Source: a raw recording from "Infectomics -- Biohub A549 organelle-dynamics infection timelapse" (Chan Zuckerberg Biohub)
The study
A collection of live, label-free and light-sheet fluorescence timelapses of A549 human lung adenocarcinoma cells carrying organelle reporters, made to follow cells that are uninfected, Zika-infected or Dengue-infected (both MOI 5). With this marker there are 12 uninfected, 6 Zika and 12 Dengue fields.

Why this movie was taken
It is one uninfected control field, well B1, with no virus or vehicle added. Top panel: fluorescence, green = G3BP1, a cytosolic protein that gathers in stress granules. A magenta viral sensor is listed, but this well shows only background there, so its cells appear to lack it. Bottom panel: label-free phase of the same field, one plane. 44 frames, 27.6 min apart, from 4 h to 23.8 h after the other wells were infected (taking the archive's time as the first frame); 0.183 µm per pixel. The fluorescence is a projection that may not span the whole cell depth, shown at gamma 0.7 with fixed contrast; the brightest parts can saturate. Bleaching, drift and focus are uncorrected. Fields of one well may overlap. The field was not chosen for any event.

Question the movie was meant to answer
Without virus, how do the distribution and brightness of G3BP1, and the shape, position and number of the cells, behave over about 20 h, as a baseline for the infected wells?

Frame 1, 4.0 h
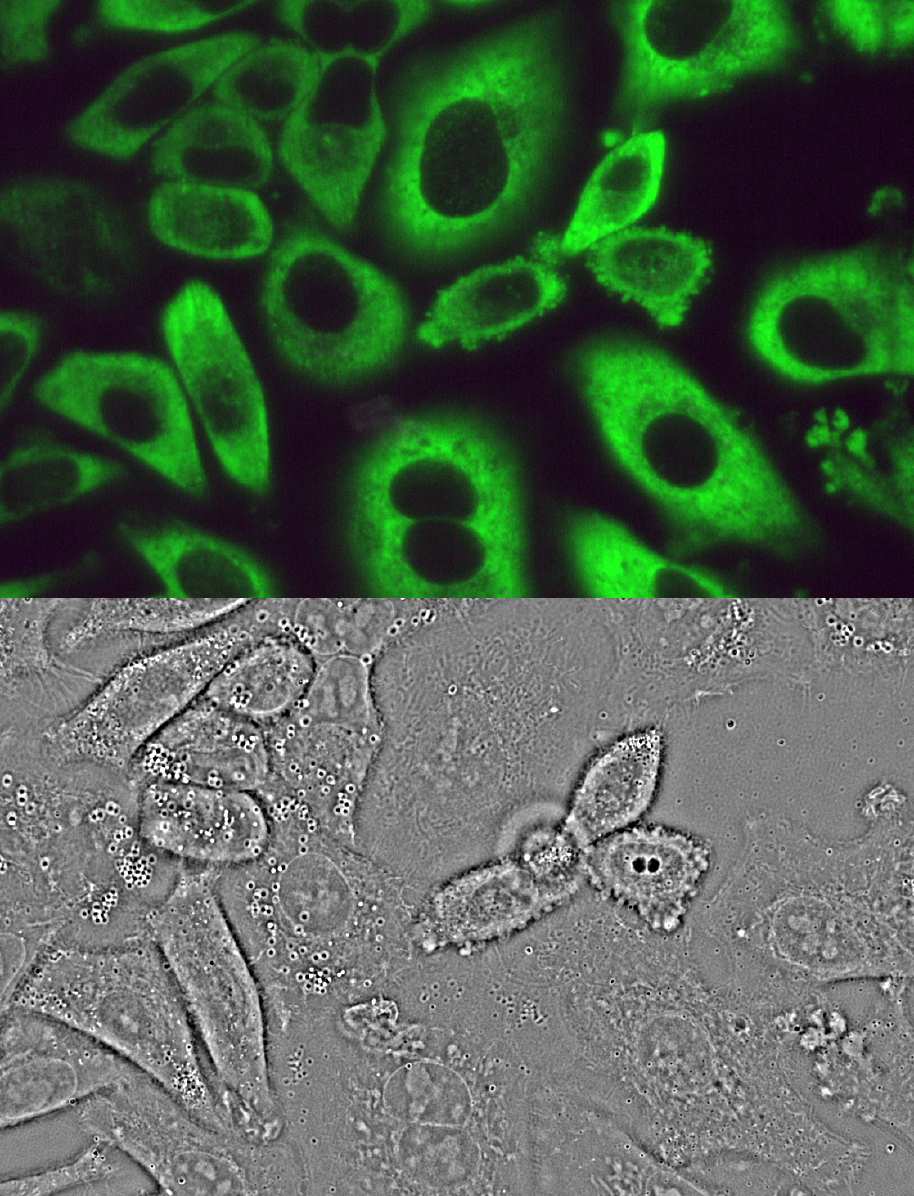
These A549 cells, a lung adenocarcinoma line, carry a G3BP1 reporter that reads out how the cytoplasm handles mRNA. G3BP1 is an RNA-binding protein that is normally dispersed in the cytosol. When stress stalls translation, mRNA released from polysomes binds G3BP1 and drives it to condense into stress granules. Work elsewhere shows that Zika and dengue interfere with this response, so this uninfected field has to show how often granules form, and how cells move, divide and die, without virus.

At the start the cells look unstressed by this measure: G3BP1 fills the cytoplasm almost evenly, is largely excluded from the nuclei, and forms no clear bright granules. Brightness differs widely between neighbours, probably from unequal reporter expression and cell thickness. Most cells are flat and spread, with nucleoli visible in phase; many hold refractile droplets or vesicles, possibly lipid. One large cell has two nuclei pressed together, suggesting an earlier failed cytokinesis or cell fusion.

Three small, compact cells meet at the centre, two with knobbly, G3BP1-filled margins. They could be respreading after division, retracting, or early in dying; later frames should decide. Clustered blebs at the right side suggest that a cell there is already damaged or dying.

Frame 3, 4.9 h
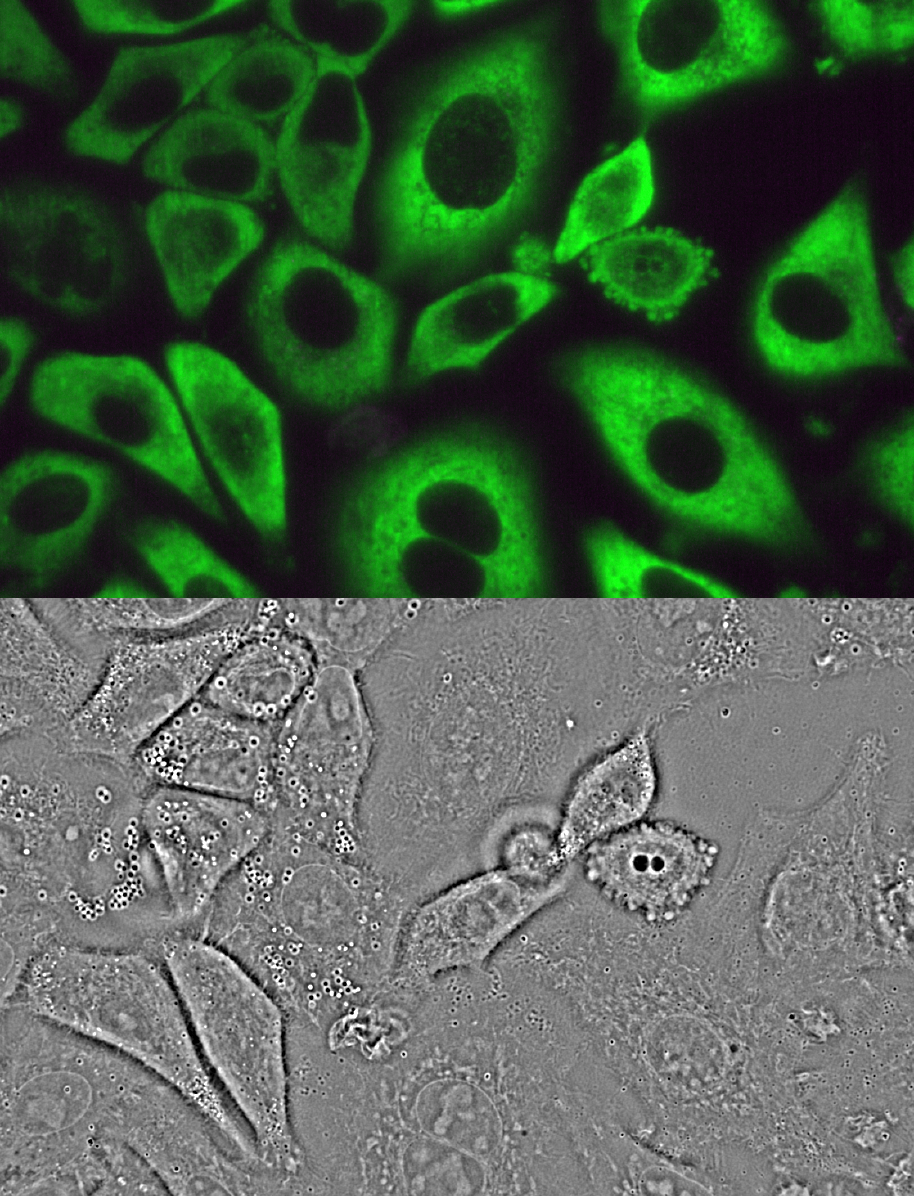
One of the compact central cells is recovering its attachment rather than dying. The left member of the trio still carries knobbly blebs at 4.5 h, but by 4.9 h its margin is smooth and it has spread into a flatter, angular shape. Blebs form where pressure pushes membrane off the actin cortex, so their loss probably means that the cortex has re-formed beneath the membrane and adhesions are pulling the edge outward. This fits respreading, perhaps after a division before the movie began. Its neighbour with two dark vacuole-like bodies keeps its blebs, so its fate remains open. The small rounded body between them contains some G3BP1, making it cell material, either a fragment or a tiny rounded cell.

At the right, a flat cell extends a tapering protrusion, consistent with migration. The bleb cluster below it has mostly gone from view, whether shed, retracted or moved.

G3BP1 remains dispersed throughout, so this remodelling occurs without visible stress granules.

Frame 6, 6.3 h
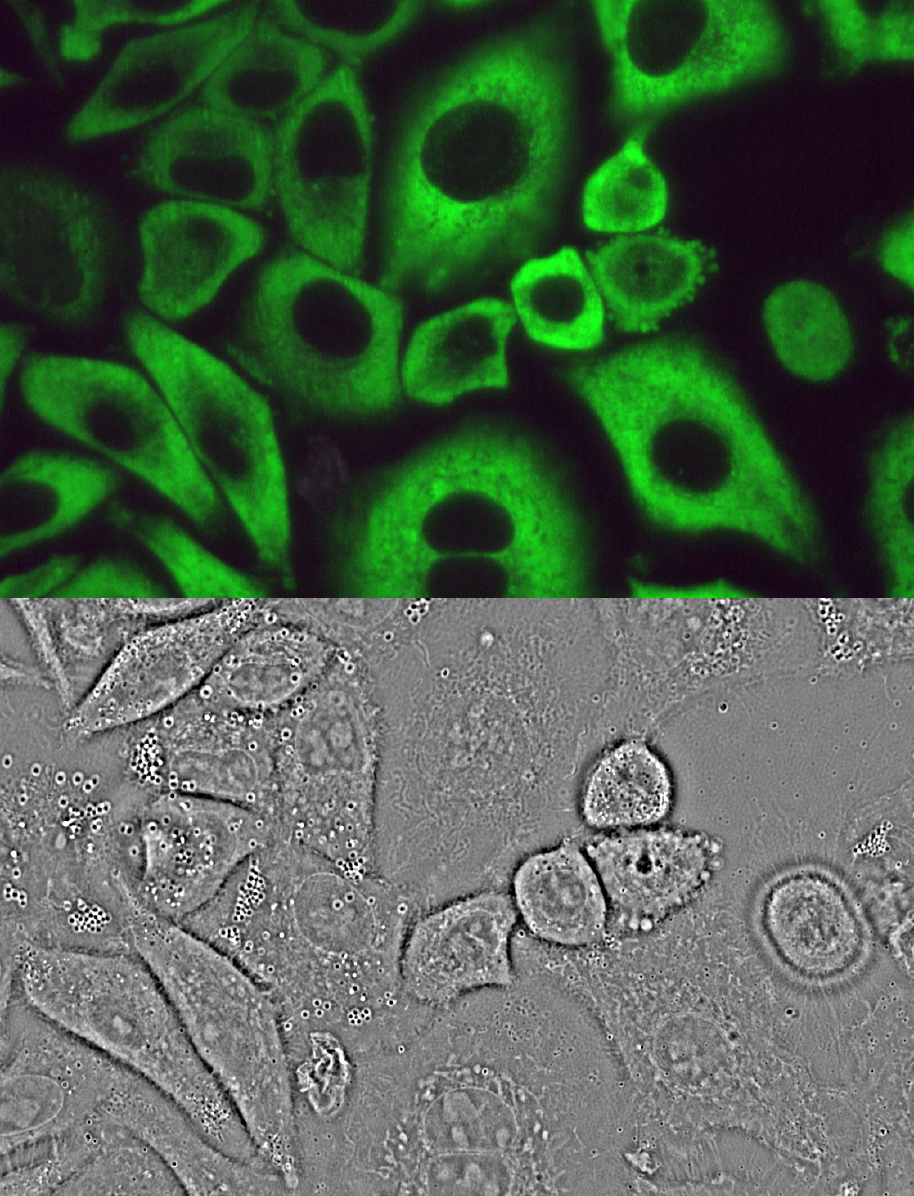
The flat cell at the right has apparently entered mitosis. At 5.8 h it is still spread and its nuclear outline is becoming indistinct; by 6.3 h it has withdrawn its long taper and become a tall, smooth ball, with fine radial lines in phase that are probably retraction fibres still holding it down. G3BP1 now fills the ball with no nuclear gap, the pattern expected once the nuclear envelope breaks down and cytosolic protein mixes into the former nuclear space. The smooth margin argues against apoptosis, but chromosomes are not clearly resolved, so division must confirm this.

At the centre, the small rounded body proves to be a cell, not a fragment: by 5.4 h G3BP1 surrounds a clear nucleus, and by 6.3 h the cell has flattened into an angular shape, as expected when adhesions form. The spindle-shaped cell above it instead retracts its lower tip and becomes compact. The blebbing neighbour remains unresolved, and no stress granules are evident.

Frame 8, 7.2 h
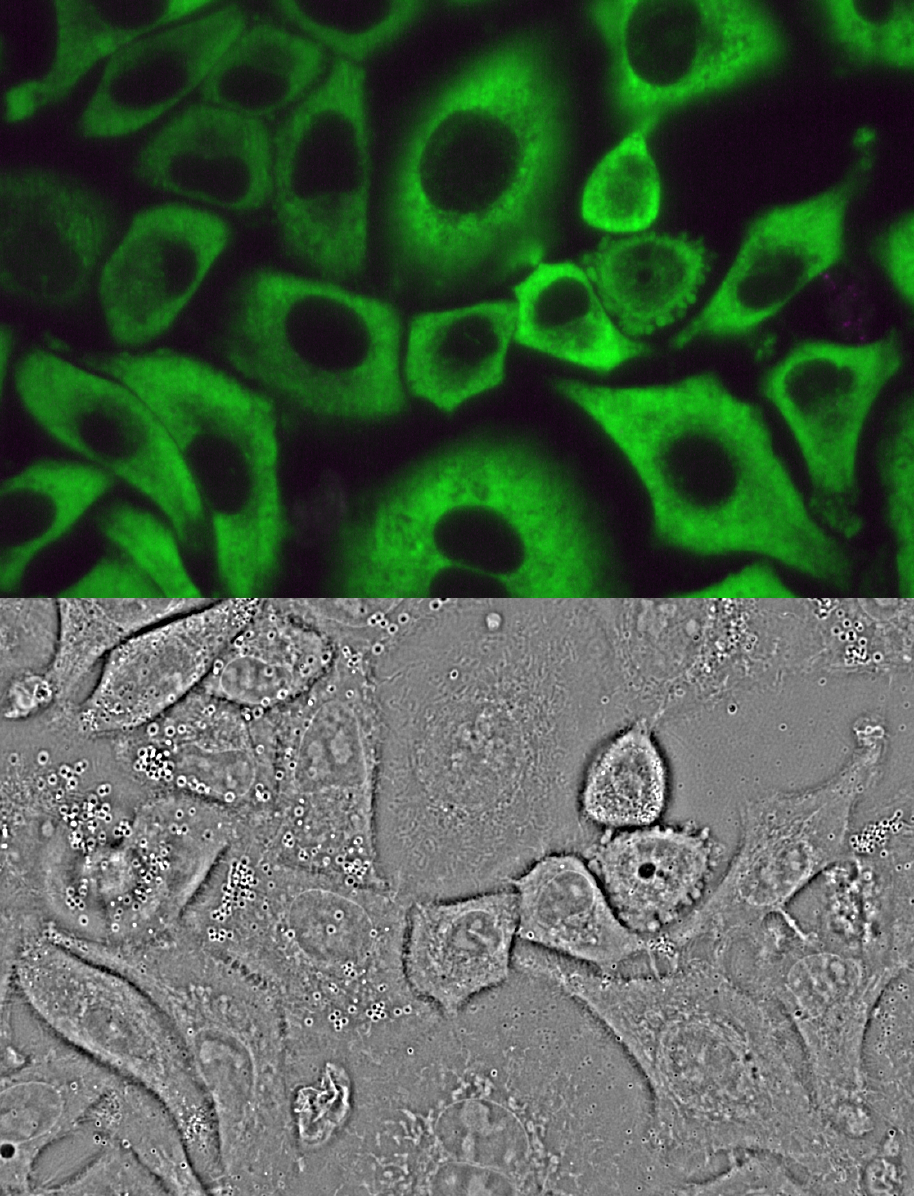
The rounded cell at the right has divided, confirming the mitosis call. Within the 28 min after 6.3 h it separated its chromosomes, split and began flattening, since by 6.8 h two angular daughters stand where the ball was. Each again has a nucleus that excludes G3BP1, so the nuclear envelopes have probably re-formed and restored the barrier to this largely cytosolic protein. By 7.2 h the daughters have elongated, with knobbly tips at their far ends, probably blebbing or retracting edges as they spread apart. A small G3BP1-containing fleck and bright threads between them could be remnants of the cytokinetic bridge, though this is not resolved.

The vesicle-rich body between the daughters lacks clear G3BP1 but gives faint specks in the sensor channel; in this well that is more likely autofluorescent debris than viral activity.

At the centre, the brightest small cell extends a foot beneath its blebbing neighbour, which now has blebs around most of its edge but keeps its G3BP1. No stress granules accompany division.

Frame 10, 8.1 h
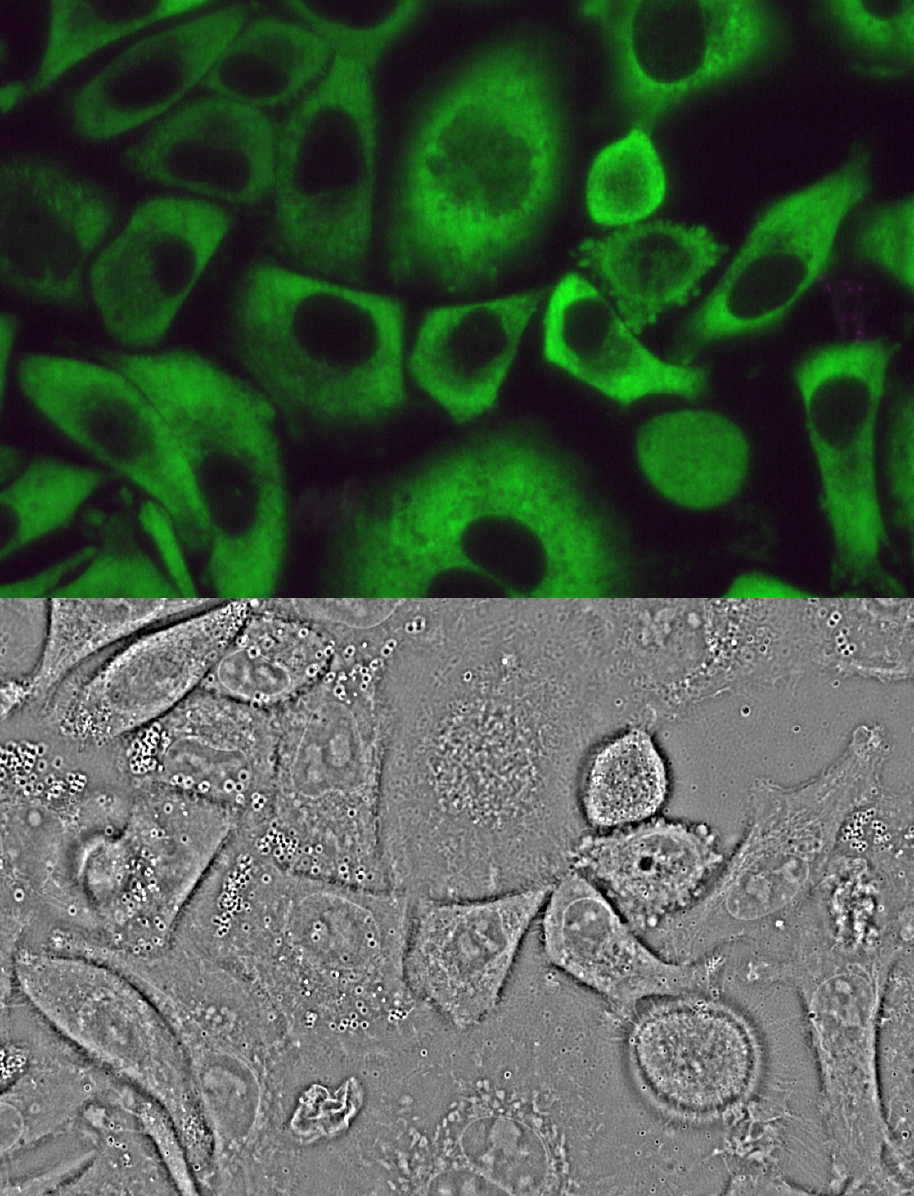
Two more cells are entering mitosis, at different stages. The broad, flat cell below the central group is still spread at 7.7 h, but its nuclear edge has blurred and a G3BP1 streak crosses the nuclear area, perhaps a fold in the envelope. By 8.1 h it is a smooth ball ringed by fine radial retraction fibres, with G3BP1 throughout, so its envelope has probably broken down.

The very large cell at upper centre kept a sharp nuclear exclusion at 7.7 h; now G3BP1 has partly entered that region and the nuclear outline in phase has given way to a coarse granular cluster, possibly condensed chromosomes. Nuclear envelope breakdown ahead of rounding fits best, but envelope rupture without mitosis is possible until it rounds or divides.

The recent daughters lose most of their knobbly tips and lengthen, consistent with respreading. The blebbing cell still holds G3BP1 and its blebs, which argues against rapid lysis. No stress granules are evident.

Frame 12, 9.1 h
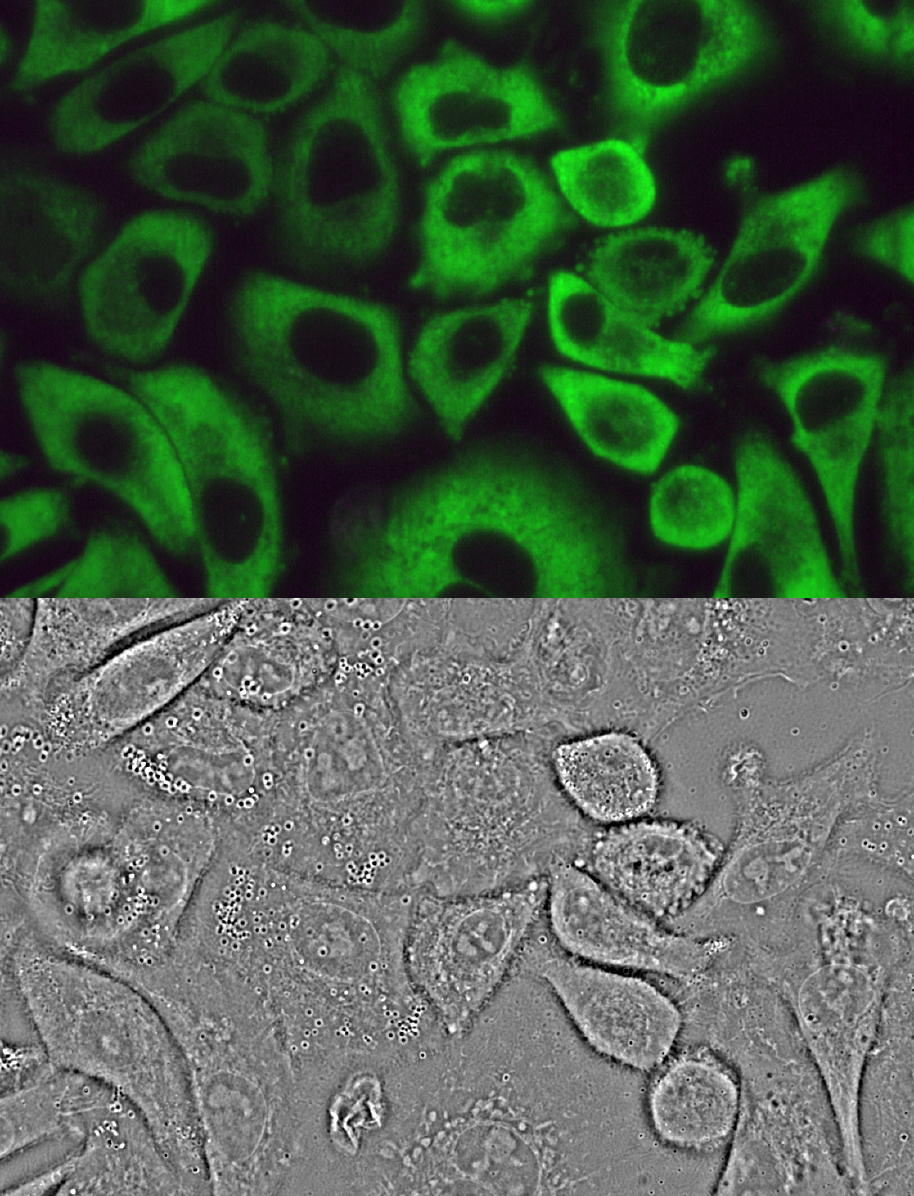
Both cells called as mitotic have divided, so the loss of the nuclear gap in the large upper cell was mitotic envelope breakdown, not isolated rupture. By 8.6 h that cell had pulled into a ball, leaving G3BP1-containing retraction fibres anchored around its old footprint. An irregular band that partly excluded G3BP1 crossed its middle, probably the aligned chromosomes. By 9.1 h two flattened daughters lie within roughly that footprint, one on either side of where the band lay. Their nuclei exclude G3BP1 again but are indented and lobed, as expected soon after envelopes re-form around chromosome masses.

The lower ball had already split by 8.6 h, yet its daughters recover unevenly: one is now angular and spreading, while its sister remains round. Both show only a faint nuclear gap, perhaps because nuclear rebuilding is incomplete or thick cytoplasm overlies the nucleus.

The persistent blebber keeps its G3BP1, but its blebs look shorter. A G3BP1-containing bleb cluster appears beside the migrating cell at the right. No stress granules are evident.

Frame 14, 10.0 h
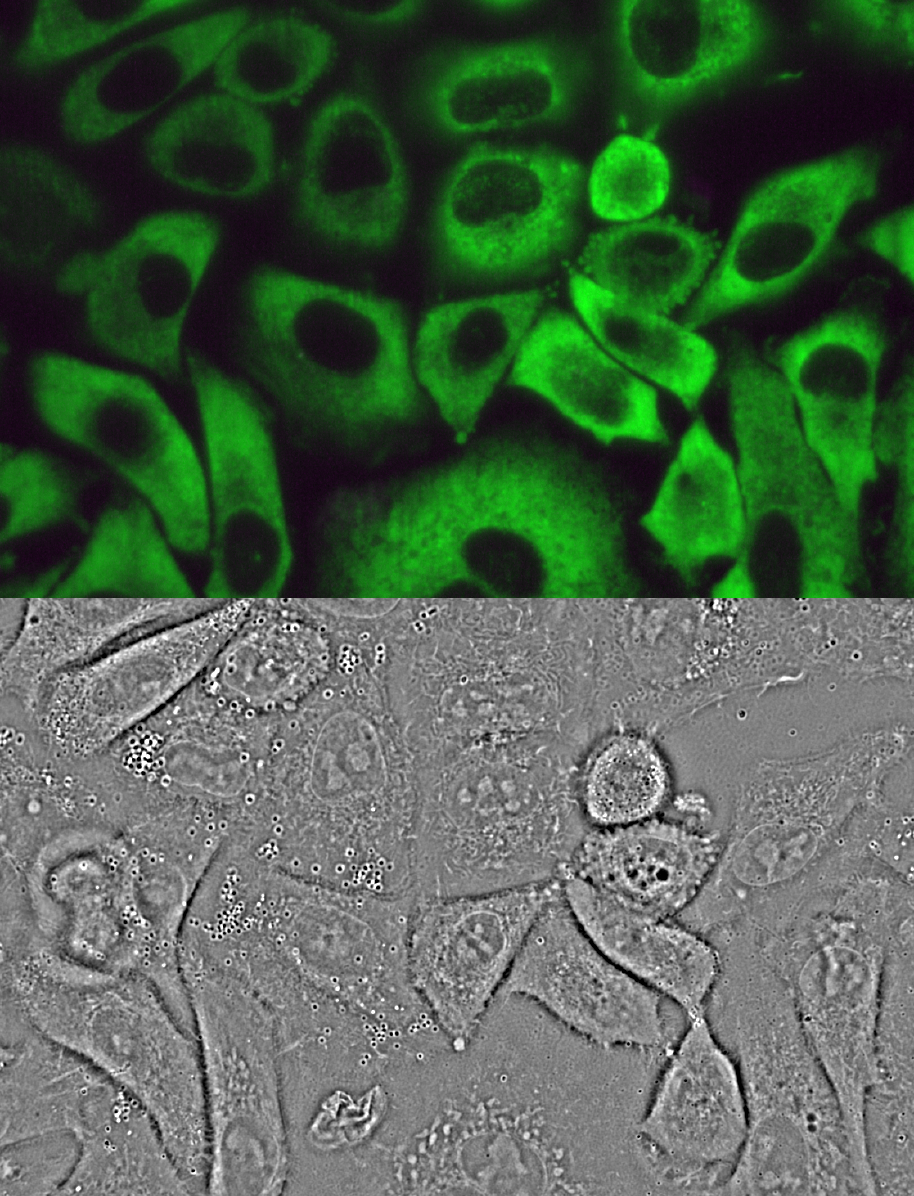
The slower sister of the lower division has now attached and spread, so its delay was a lag in recovery rather than a failure. It is pear-shaped at 9.5 h and angular by 10.0 h, with a tip touching the spindle cell above. Its nuclear gap is still faint, so thick cytoplasm may still overlie the nucleus. The upper daughters' nuclei look fuller, with nucleolus-like bodies again visible in phase, as expected when nuclei re-expand after mitosis.

The small cell above the blebber does the opposite, pulling into a ball with short G3BP1-containing tethers. A faint central gap remains, so early mitotic rounding and simple detachment are both possible. At the left, a round body with an out-of-focus halo becomes two-lobed between 9.5 and 10.0 h, and a dim G3BP1 lobe appears beside its neighbour. It is probably a rounded cell lying on that neighbour, mostly above the imaged depth; cytokinesis is possible, but phase alone cannot show it or exclude dying material.

The blebber keeps its blebs, G3BP1 and nuclear gap, and dark vacuole-like bodies are conspicuous. No clear stress granules form.

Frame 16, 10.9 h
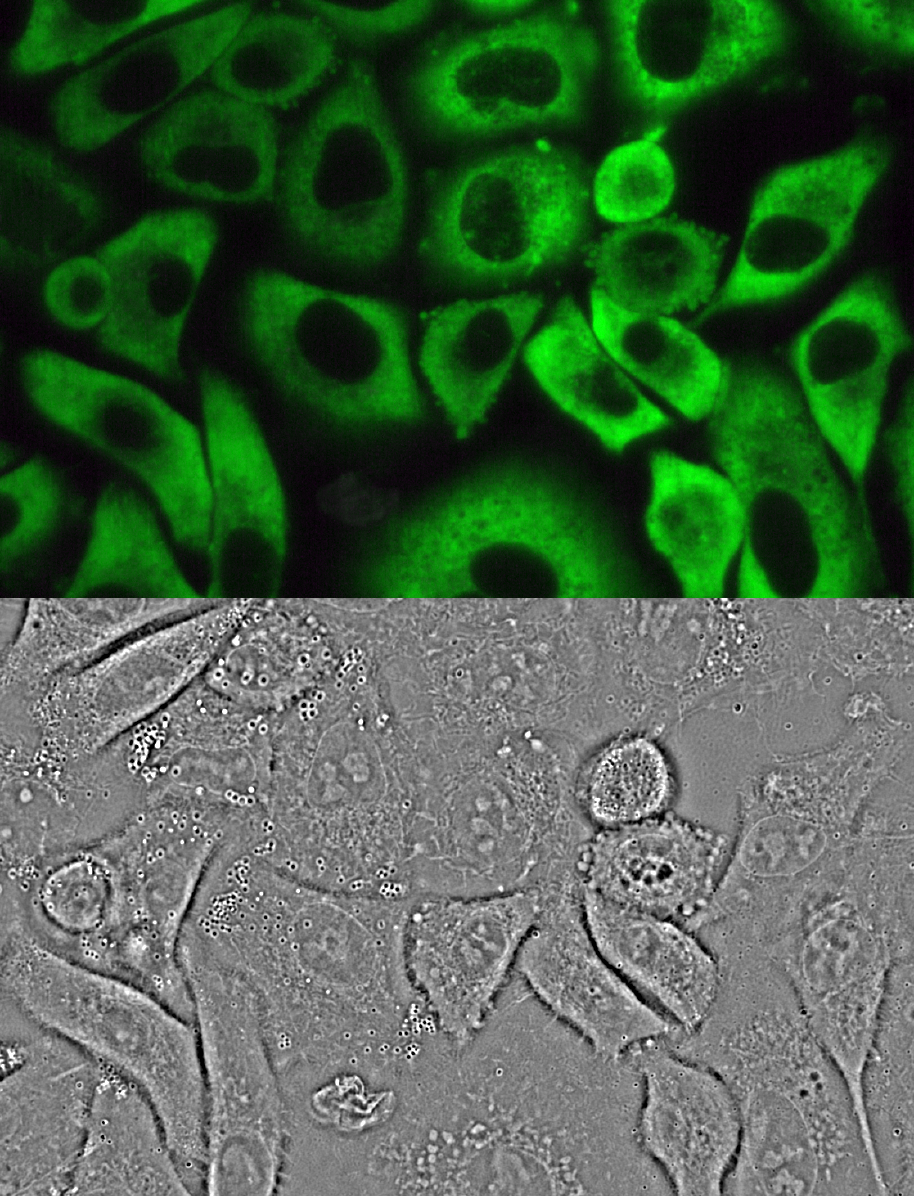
The daughters of the lower division are restoring their nuclear compartments at different rates. The upper, presumed sister regains a clear G3BP1-poor nucleus by 10.4 h, while the slower one shows only a faint gap by 10.9 h and has withdrawn the tip that touched the spindle cell. In the upper pair, one nucleus keeps expanding after mitosis, its G3BP1-poor area growing from about 120 µm² at 9.5 h to 160 µm² at 10.9 h. The other relaxes from a kidney shape at 10.4 h to an oval, covering about 150 µm² at both 10.0 and 10.9 h, so it is rounding more than growing.

The ball above the blebber stays undivided and round, and its central gap is clearer. An intact nucleus and the delay make detachment or shrinkage more likely than mitosis, though early prophase is not excluded.

At the left, the two lobes come apart by 10.4 h and meet different ends. By 10.9 h one is a round cell with G3BP1 around a nucleus-like gap, brought into the imaged depth; the other has shrunk to a refractile patch over the neighbouring cell, with no nucleus of its own. That argues against cytokinesis.

The triangular cell's lower margins turn knobbly, suggesting blebbing or retraction. No clear stress granules form.

